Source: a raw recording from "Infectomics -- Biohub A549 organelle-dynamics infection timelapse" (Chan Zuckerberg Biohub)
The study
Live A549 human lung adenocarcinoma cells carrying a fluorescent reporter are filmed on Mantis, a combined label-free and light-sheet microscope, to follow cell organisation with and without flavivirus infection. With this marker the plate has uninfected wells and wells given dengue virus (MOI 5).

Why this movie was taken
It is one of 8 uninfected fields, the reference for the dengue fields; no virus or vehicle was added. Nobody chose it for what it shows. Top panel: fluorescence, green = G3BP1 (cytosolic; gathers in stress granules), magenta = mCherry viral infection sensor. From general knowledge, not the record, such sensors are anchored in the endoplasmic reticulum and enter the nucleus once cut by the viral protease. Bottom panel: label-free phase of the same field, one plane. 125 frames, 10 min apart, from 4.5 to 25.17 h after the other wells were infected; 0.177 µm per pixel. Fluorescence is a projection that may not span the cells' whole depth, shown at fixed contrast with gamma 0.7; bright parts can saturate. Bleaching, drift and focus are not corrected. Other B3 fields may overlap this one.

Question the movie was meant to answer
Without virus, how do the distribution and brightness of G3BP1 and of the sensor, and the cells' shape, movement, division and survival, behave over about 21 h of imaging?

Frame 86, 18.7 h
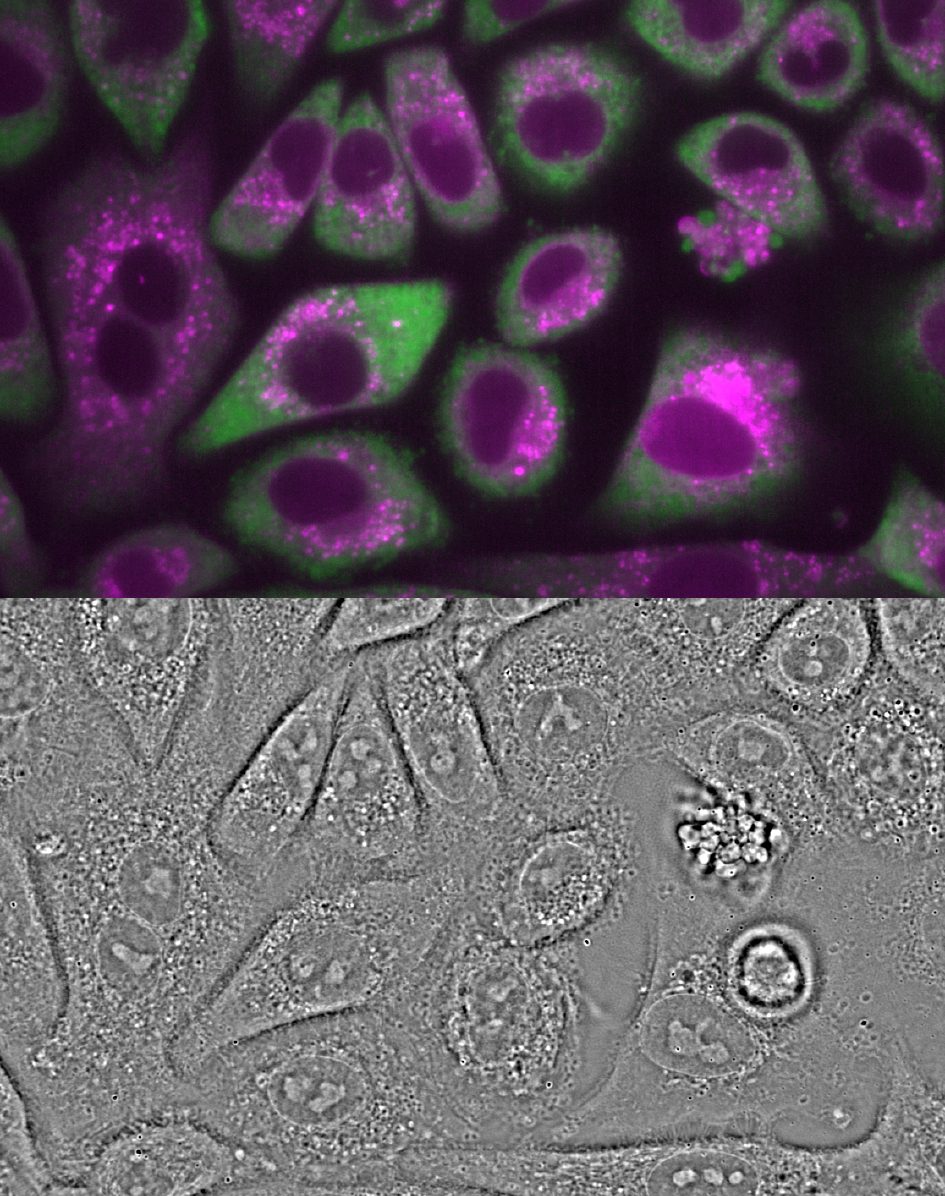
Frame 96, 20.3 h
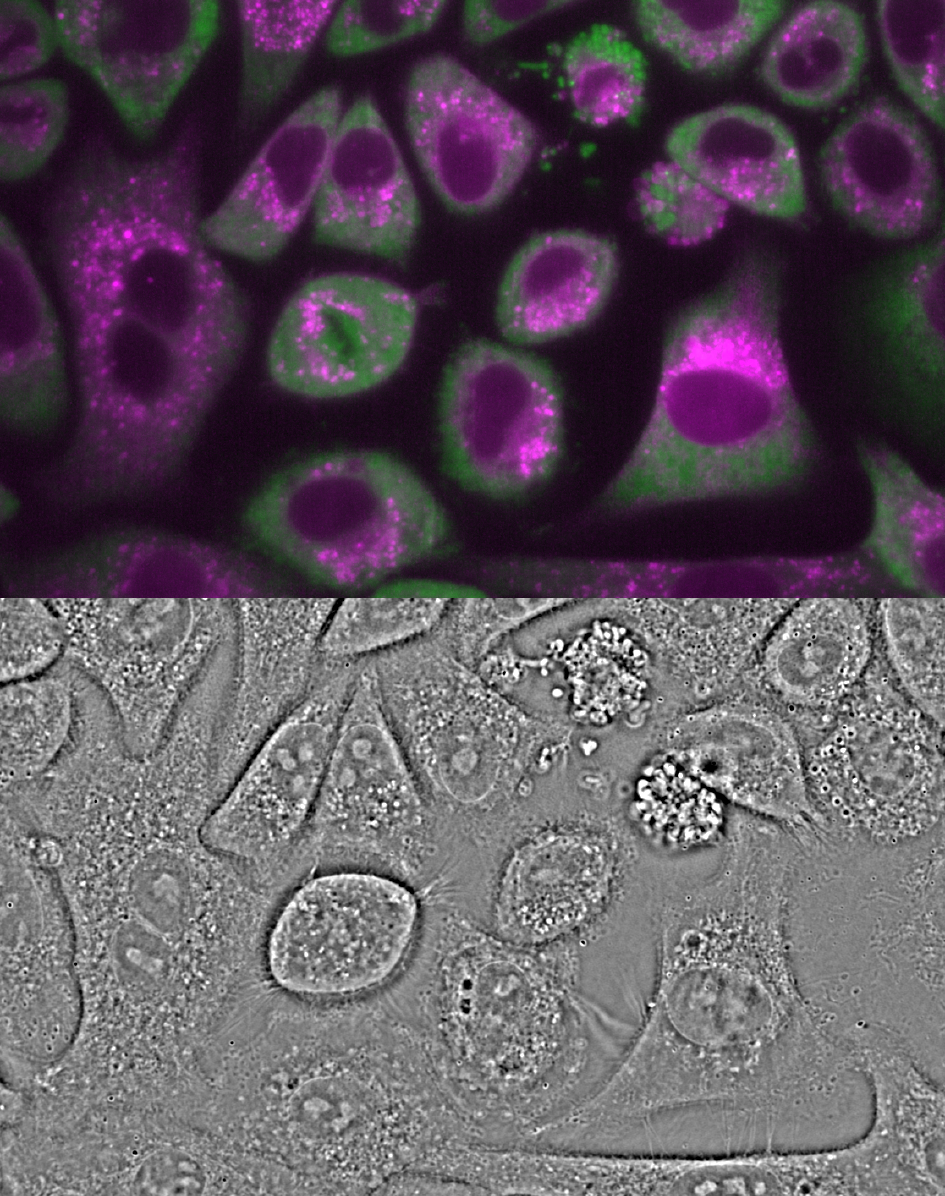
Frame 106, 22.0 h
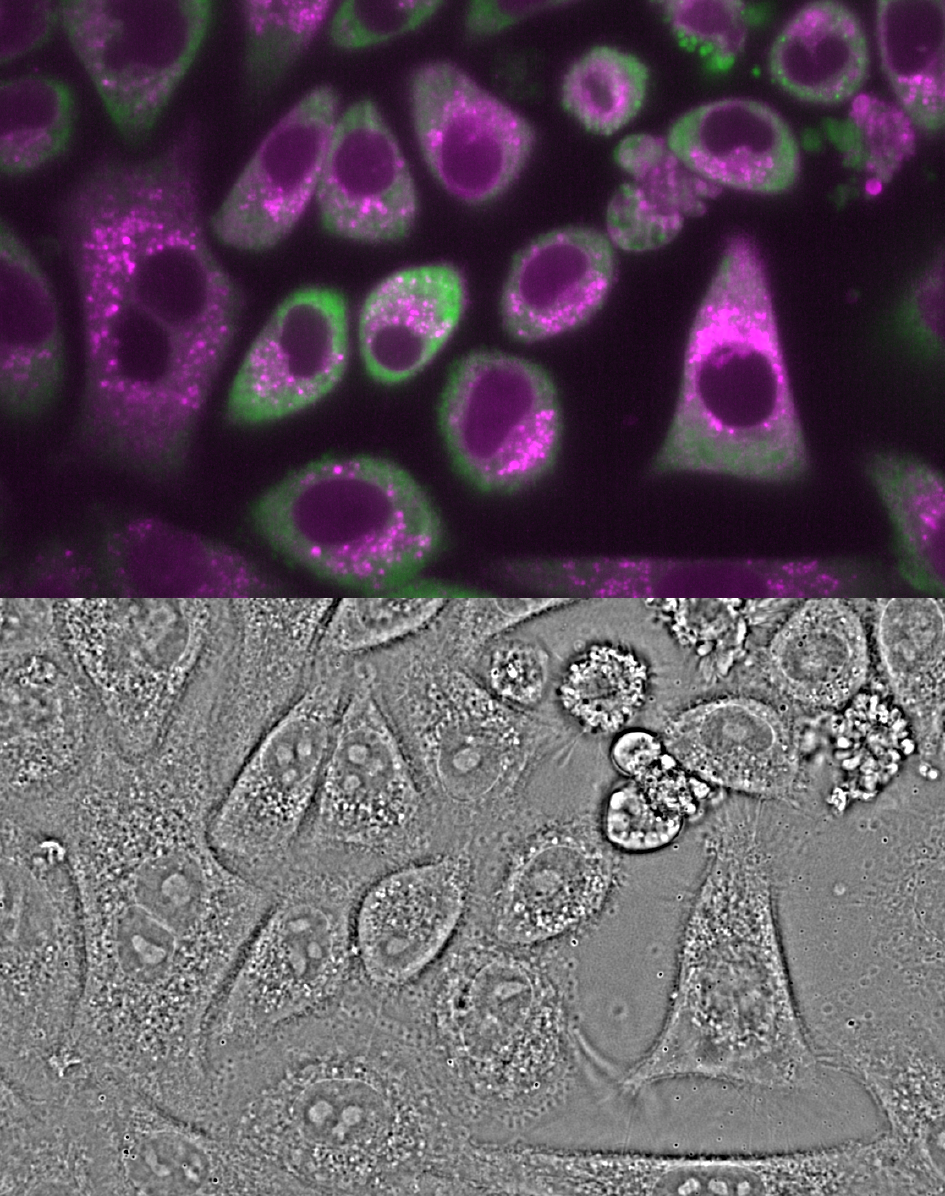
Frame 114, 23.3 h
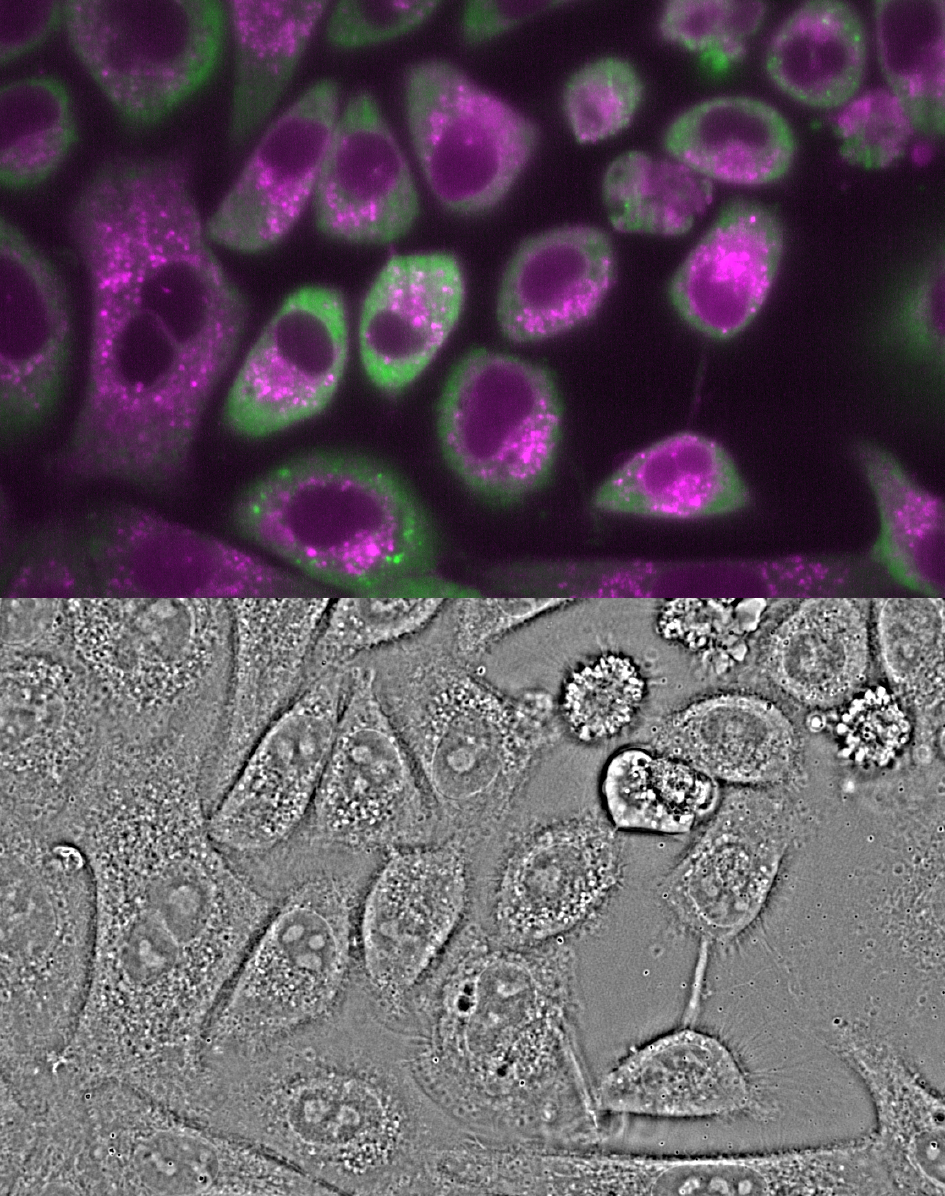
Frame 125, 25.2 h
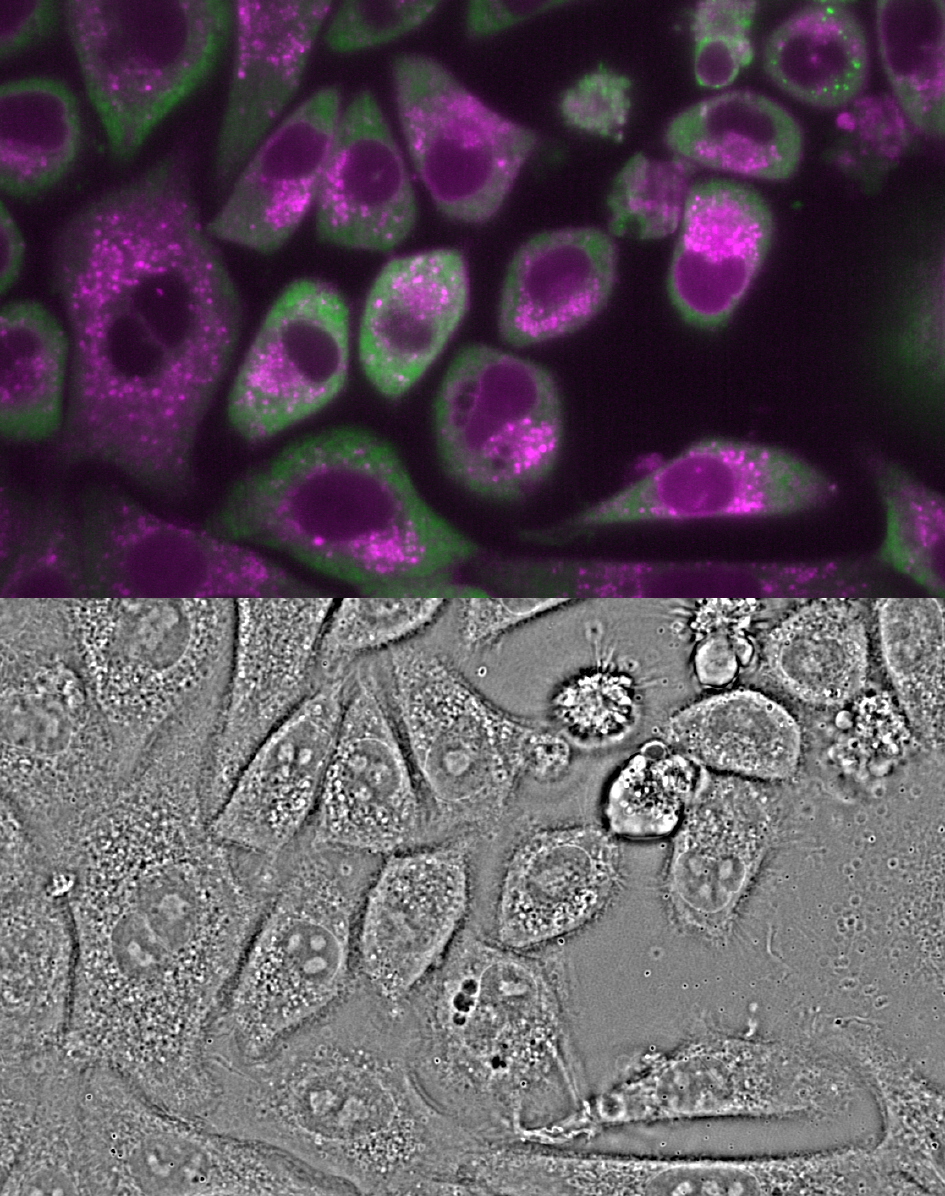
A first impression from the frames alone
Nucleus loses its diffuse sensor before it admits G3BP1 and before the cell rounds. Frames: at 22.0 h the nucleus has lost much of its diffuse sensor, yet it is still a sharply outlined region excluding G3BP1 and puncta in a cell that is still spread; by 22.2 h the cell is round and mixed. Established: pore complexes disassemble stepwise at mitotic entry, so small proteins can cross before the envelope ruptures. Inference: the order suggests the nuclear pool is a small soluble species, such as a free mCherry fragment, while G3BP1 is held in larger complexes. It would make the sensor an accidental marker of early envelope permeabilisation.

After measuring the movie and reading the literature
Nucleus leaks its sensor before letting G3BP1 in
In one dividing cell clearly, and in four others more weakly, out of 13 followed, red sensor drops in the nucleus while G3BP1 is still largely kept out, which fits the known stepwise failure of the nuclear barrier as cells enter division.

The nucleus of a dividing cell must open so that the spindle can reach the chromosomes. What this film cannot test comes first: it has no lamin, pore or DNA marker, frames are 10 min apart, and fluorescence is a projection. Cause and molecular size are therefore inferred.

What is seen is clear in one cell. For over two hours the nucleus of the sensor-rich cell holds a diffuse red signal; in one step it falls from 292 to 114 units (282 to 96 in a disc clear of the indented rim), while G3BP1 stays out (12 to 15 units, against about 170 around) and the cell is still spread, though 14% smaller. One frame later the cell has rounded and G3BP1 fills it. Seventeen other nuclei change by 0.88-1.06 over those frames, and among 4,955 nuclear steps this is the most extreme.

Could the projection have made it? Probably not here: the nuclear minimum (89) matches the sensor-poor zone after mixing (103, 84), whole-cell sensor falls only 6%, and G3BP1 stays low. But the gain in the cytosol depends on the region chosen (107 to 163 in one, 183 to 200 in another), so export is supported rather than proven.

Repeats are weaker. Of 13 sensor-positive divisions measured in four movies, five show a drop, two are borderline and six show none, including all three in the dengue field. All five positives are from one well. Their nuclei shrink 12-23%, so a section effect could explain some of the weaker four, although one nucleus shrank 15% with no drop. Two of these four show no cytosolic rise, and unrelated nuclear steps reach similar values (0.72). In one division (main frame 12) G3BP1 had entered while local sensor was still high, so a fixed order in every cell is not shown. If all five count, the state lasts about four minutes, with wide error.

The best reading is that the pore barrier fails before the envelope opens fully. This is established: in DT40 cells 3xGFP-NLS leaks while the lamina looks intact (PMC8823707), and in HeLa an mCherry-NLS dilutes about fourfold at permeabilisation (PMC5778756), near the 2.6-3-fold drop here. The first reader's inference of a small free mCherry fragment is not established, because a larger NLS cargo does the same. Loss of import may contribute, and G3BP1 may lag because of RNA binding.

No paper accompanies the record. Only the pairing of a viral sensor with G3BP1 was not found in print. Imaging at 30-60 s with lamin or nucleoporin markers, and a blot, would settle it.

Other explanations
1. Section height or nuclear deformation: the projection may sample less nucleoplasm or less haze as the nucleus changes. For: all five nuclei shrink 12-23%, and levels in the weak four start near the floor. Against, for the target: x0.34 in a disc clear of the indentation, G3BP1 still low, total nearly conserved; and field_B_3_000001 f99 shrank 15% with no drop (0.97). A systematic shrink-matched control was not run. About 0.08 for the target, about 0.3 for each weak case.
2. Import stops or export rises with the pore barrier otherwise intact. Not separable at 10 min; about 0.07 as sole cause, likely a contributor if the species carries an NLS.
3. Degradation or bleaching. Against: sum falls 6%, neighbours unaffected. <0.03.
4. G3BP1 late because it is bound to RNA or ribosomes or is actively kept out, with the envelope equally open to both. Not excluded; about 0.3 as contributor. Changes the reason, not the order.
5. Bad frame, saturation, bleed-through. Against: nuclear values unsaturated, neighbours normal. <0.01.
6. Chance of sampling with no fixed order across cells. main f12 leaves this open; about 0.1.

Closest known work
Nearest, opened (passages): PMC8823707, Mol Cell 2022. In DT40 cells 3xGFP-NLS leaks while lamin B1 looks intact, and is evenly dispersed in >60% of cells at 10 min when lamina is fragmented in 33%; it says this confirms Dultz 2008 and Lenart 2003. Same: nuclear reporter leaves before full breakdown. Differs: synchronised chicken cells, lamina as the late marker; it also finds cytoplasmic proteins entering early, which is in tension with a general late entry.
PMC5778756, opened (passages), BMC Biol 2018: HeLa MS2-mCherry-NLS dilutes about fourfold (threefold volume) at permeabilisation, near the 2.6-3-fold here; notes that prophase cells have yet to complete rounding. No late-entering protein compared.
PMC13399571, opened (passages): mCherry unexpectedly in HeLa nuclei; no mitotic link in the passages read.
PMC10355831 (abstract only): stepwise pore disassembly in C. elegans. PMC9640912 (abstract only): dengue protease-cleaved ER reporter. Dultz 2008 could not be opened.
Left as new: only the pairing of a viral-protease sensor with G3BP1 in unsynchronised A549 cells.

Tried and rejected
Drops normalised to the frame median: noisy in field_B_3_000001 because detected nuclei change between frames; replaced by paired-step normalisation. Phase rounding detector: missed divisions and picked dead cells; replaced by hole loss followed by G3BP1 admission, checked by eye. Apoptotic and tracking hits (main f97; C2 f59, f75, f81, f84 and others) and divisions of cells with almost no sensor (field_B_3_000001 f15, C2 f18) were excluded. First multi-movie segmentation gave no output. Searches on starfish oocytes and G3BP1 in mitosis gave nothing closer. Not run: a shrink-matched control, and measurement of divisions missed by the detector.

